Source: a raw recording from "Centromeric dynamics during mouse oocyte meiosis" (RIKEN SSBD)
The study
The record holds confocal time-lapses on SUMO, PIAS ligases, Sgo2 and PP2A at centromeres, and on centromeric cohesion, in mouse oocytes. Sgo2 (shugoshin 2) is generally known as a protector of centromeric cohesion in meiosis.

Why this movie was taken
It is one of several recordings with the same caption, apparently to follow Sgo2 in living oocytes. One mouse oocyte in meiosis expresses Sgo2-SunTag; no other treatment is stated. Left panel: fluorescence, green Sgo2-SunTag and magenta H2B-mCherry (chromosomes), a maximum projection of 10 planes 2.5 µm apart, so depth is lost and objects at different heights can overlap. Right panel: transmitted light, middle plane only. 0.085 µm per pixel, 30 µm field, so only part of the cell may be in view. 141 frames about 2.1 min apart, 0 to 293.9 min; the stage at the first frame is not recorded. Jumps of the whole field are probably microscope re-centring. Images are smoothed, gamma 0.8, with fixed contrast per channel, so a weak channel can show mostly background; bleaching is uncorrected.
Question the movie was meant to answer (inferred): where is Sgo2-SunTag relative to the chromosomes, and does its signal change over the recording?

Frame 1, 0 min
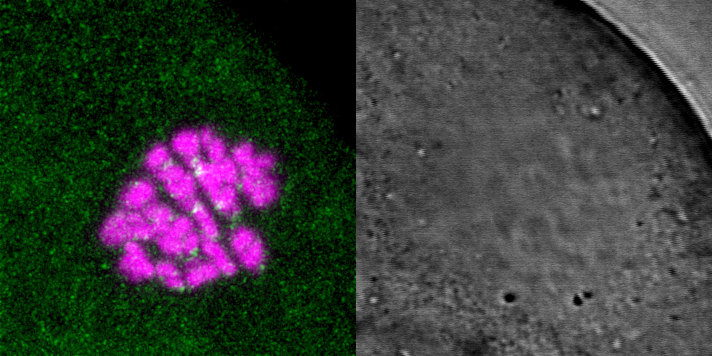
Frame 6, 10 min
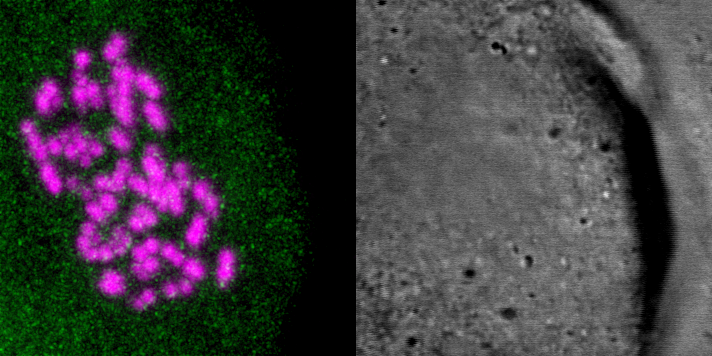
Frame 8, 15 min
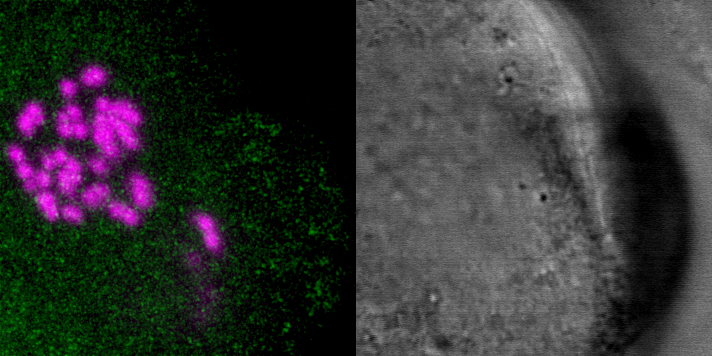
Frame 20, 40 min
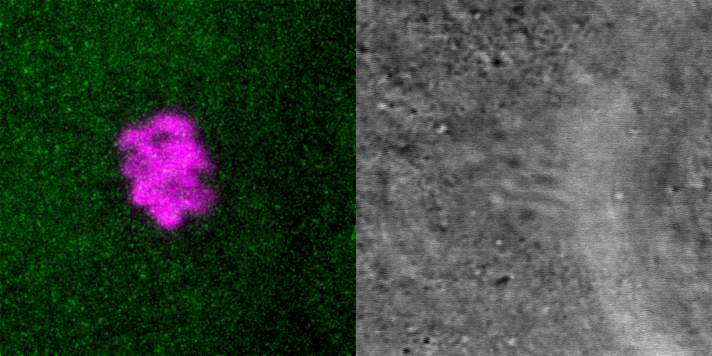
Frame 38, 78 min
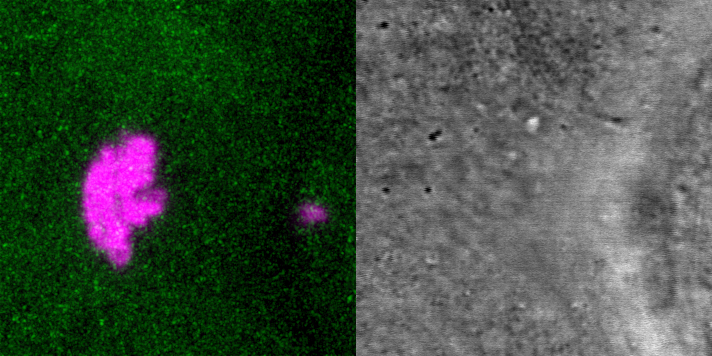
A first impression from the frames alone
Sgo2-SunTag leaves centromeres within minutes of homolog separation, when sister cohesion should still need protection. Seen: foci between and at the ends of bivalents at 0 to 2 min dim by 4 to 6 min as the bodies split, and little focal signal remains by 8 to 10 min, while cytoplasmic signal persists. Known: Sgo2 protects centromeric cohesin at anaphase I, and fixed mouse oocytes keep endogenous Sgo2 beside kinetochores into telophase I (PMC8629431), whereas spermatocytes lose it by the end of telophase I (PMC2652116). Inference: anaphase I may release most Sgo2 almost as separase acts, through lost tension, falling kinase activity or degradation, leaving a small pool or already completed protection. A reporter that binds less stably than native Sgo2 is the main alternative.

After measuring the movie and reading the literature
Cohesion guardian Sgo2 leaves chromosomes during anaphase I
In all four live mouse eggs examined, spots of a labelled copy of the cohesion-protecting protein Sgo2 fade from the chromosomes to below the movie's detection limit within about 10 minutes around the first chromosome separation and return before the second, a cycle already described in print.

What could not be tested comes first. The movies are processed projections of one reporter, with no mutant, second tag or endogenous stain, so cause is untested; and "gone" means below detection. When I added 20 artificial foci to foci-free frames, those at half strength were recovered in 4 of 4 movies, at 30% in 3 of 4, at 10% in none. A residual pool of roughly 20-30% per centromere could be present.

Within that limit the first reader's observation is right. Sister chromatids must stay joined when homologs part, and Sgo2 guards that link. In the main movie Sgo2 foci fade over frames 1-7 (0.93, 1.07, 0.65, 0.46, 0.14, 0.16, -0.04 of pre-anaphase). Its baseline is two frames, but three other oocytes with longer baselines do the same. In 4 of 4, signal reaches background 2-5 frames after parting is first visible, and both chromosome sets lose it together while in view. Foci return in meiosis II in 4 of 4, which rules out bleaching. The gap, timed on the egg's own chromosomes, is 65-84 min in 3 of 4; in L2 the field followed the polar body.

The interpretation needs narrowing. Foci still hold 0.46-0.86 of baseline at the first clearly parted frame in 4 of 4, and in L11 alone 0.67 with the sets 15 um apart. So the reporter is present when homologs separate, and the question of what protects cohesion belongs to the time afterwards. Against a clean story, L4 and L2 begin to lose signal before visible parting, and cytoplasmic green does not fall in the main movie. The latter cannot separate release from destruction, since SunTag label normally outlives its target.

Print already explains the pattern. PMC12436617, the nearest paper opened, says most endogenous Sgo2 is displaced at meiosis I exit and re-recruited toward metaphase II, and names undetectable Sgo2 or the SUMO pathway as what bridges the gap. PMC12017502 shows a live SGO2 reporter degraded in anaphase I through APC/C motifs. PMC8629431 reports SGOL2 beside kinetochores into telophase I, which fits a residue too weak for these movies. The source is inferred to be Ding et al. 2018, cited in PMC12436617; I could not open it, but recall its abstract beginning from undetectable shugoshin after anaphase I.

Conclusion: a real, repeated event with a known explanation. What might be left is the two-minute timing, and raw stacks are needed to say whether Sgo2 truly reaches zero.

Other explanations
1. Release without destruction (falling kinase activity, lost tension), about 40% as a contributor. For: cytoplasmic green flat or rising in the main movie. That is weak evidence, since in the usual SunTag design the green antibody fragment stays fluorescent when its target is destroyed (established knowledge; this construct not checked). Tension loss alone is disfavoured by L11 only (1 of 4), where foci ride on poleward-moving dyads.
2. A residual centromere pool hidden below detection, about 50%. For: the spike-in test cannot see foci at 10% in any movie and barely at 20%; fixed oocytes show SGOL2 just proximal to kinetochores from MI to TI (PMC8629431). Against: nothing in these movies.
3. Reporter binds less stably than native Sgo2, about 20%. Untested: no other tag in the record's opened movies. Against: full-strength return in MII and agreement with statements on endogenous Sgo2.
4. Bleaching, below 1%: foci return to at least the MI measure in 4 of 4.
5. Focus or depth, below 3%: both sets lose foci while in view, 4 of 4. Raw z-planes were not available, so individual foci between planes 2.5 um apart are not excluded.
6. H2B bleed-through, below 1%: foci vanish while H2B stays bright.

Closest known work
Nearest opened: PMC12436617 (opened). Same: states most endogenous Sgo2 is displaced from pericentromeric chromatin at meiosis I exit and recruited again toward metaphase II, and proposes very low, undetectable Sgo2 and/or the SUMO pathway for the gap. Differs: no 2-min live focus timing in the passages read.
PMC12017502 (opened): live SGO2 reporter degraded in anaphase I, n = 17, APC/C motifs. Differs: whole-oocyte signal every 10 min.
PMC8629431 (opened): SGOL2 next to kinetochores from MI to TI in super-resolution. Differs: signal retained into TI.
PMC2652116 (opened): spermatocytes lose SGOL2 at telophase I/early interkinesis and reload. Differs: male, fixed, later.
PMC8013787 (opened): Sgol2 in mouse oocyte meiosis II; persists around kinetochores as sisters separate. Different division.
Ding 2018: not opened.
Left as new: only the 2-min timing relative to parting in four oocytes, if the source does not plot it.

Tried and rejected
Corrected after the check: my earlier estimate that only a few percent residue could hide was wrong; the spike-in puts it at about 20-30% per focus, 30-50% in the main movie. The 65-94 min gap was narrowed to 65-84 min on the egg set in 3 of 4, because L2 follows the polar-body set. Rejected: bleaching (return in 4 of 4), focus as sole cause (both sets, 4 of 4), bleed-through. Uninformative: cytoplasmic level as a test of release against degradation. Could the movie's processing have produced it? Maximum projection, smoothing, gamma and fixed contrast cannot make foci fall in both sets and return, but they hide weak foci, and the clipped black level makes the fall look more complete than it may be. Spreading chromosomes enlarge the sampled area (main 21,000 to 27,000 px), which changes the noise term; it was matched by equal-sized cytoplasm samples. Late MII losses in the main movie and L2 not interpreted, because the field moves.

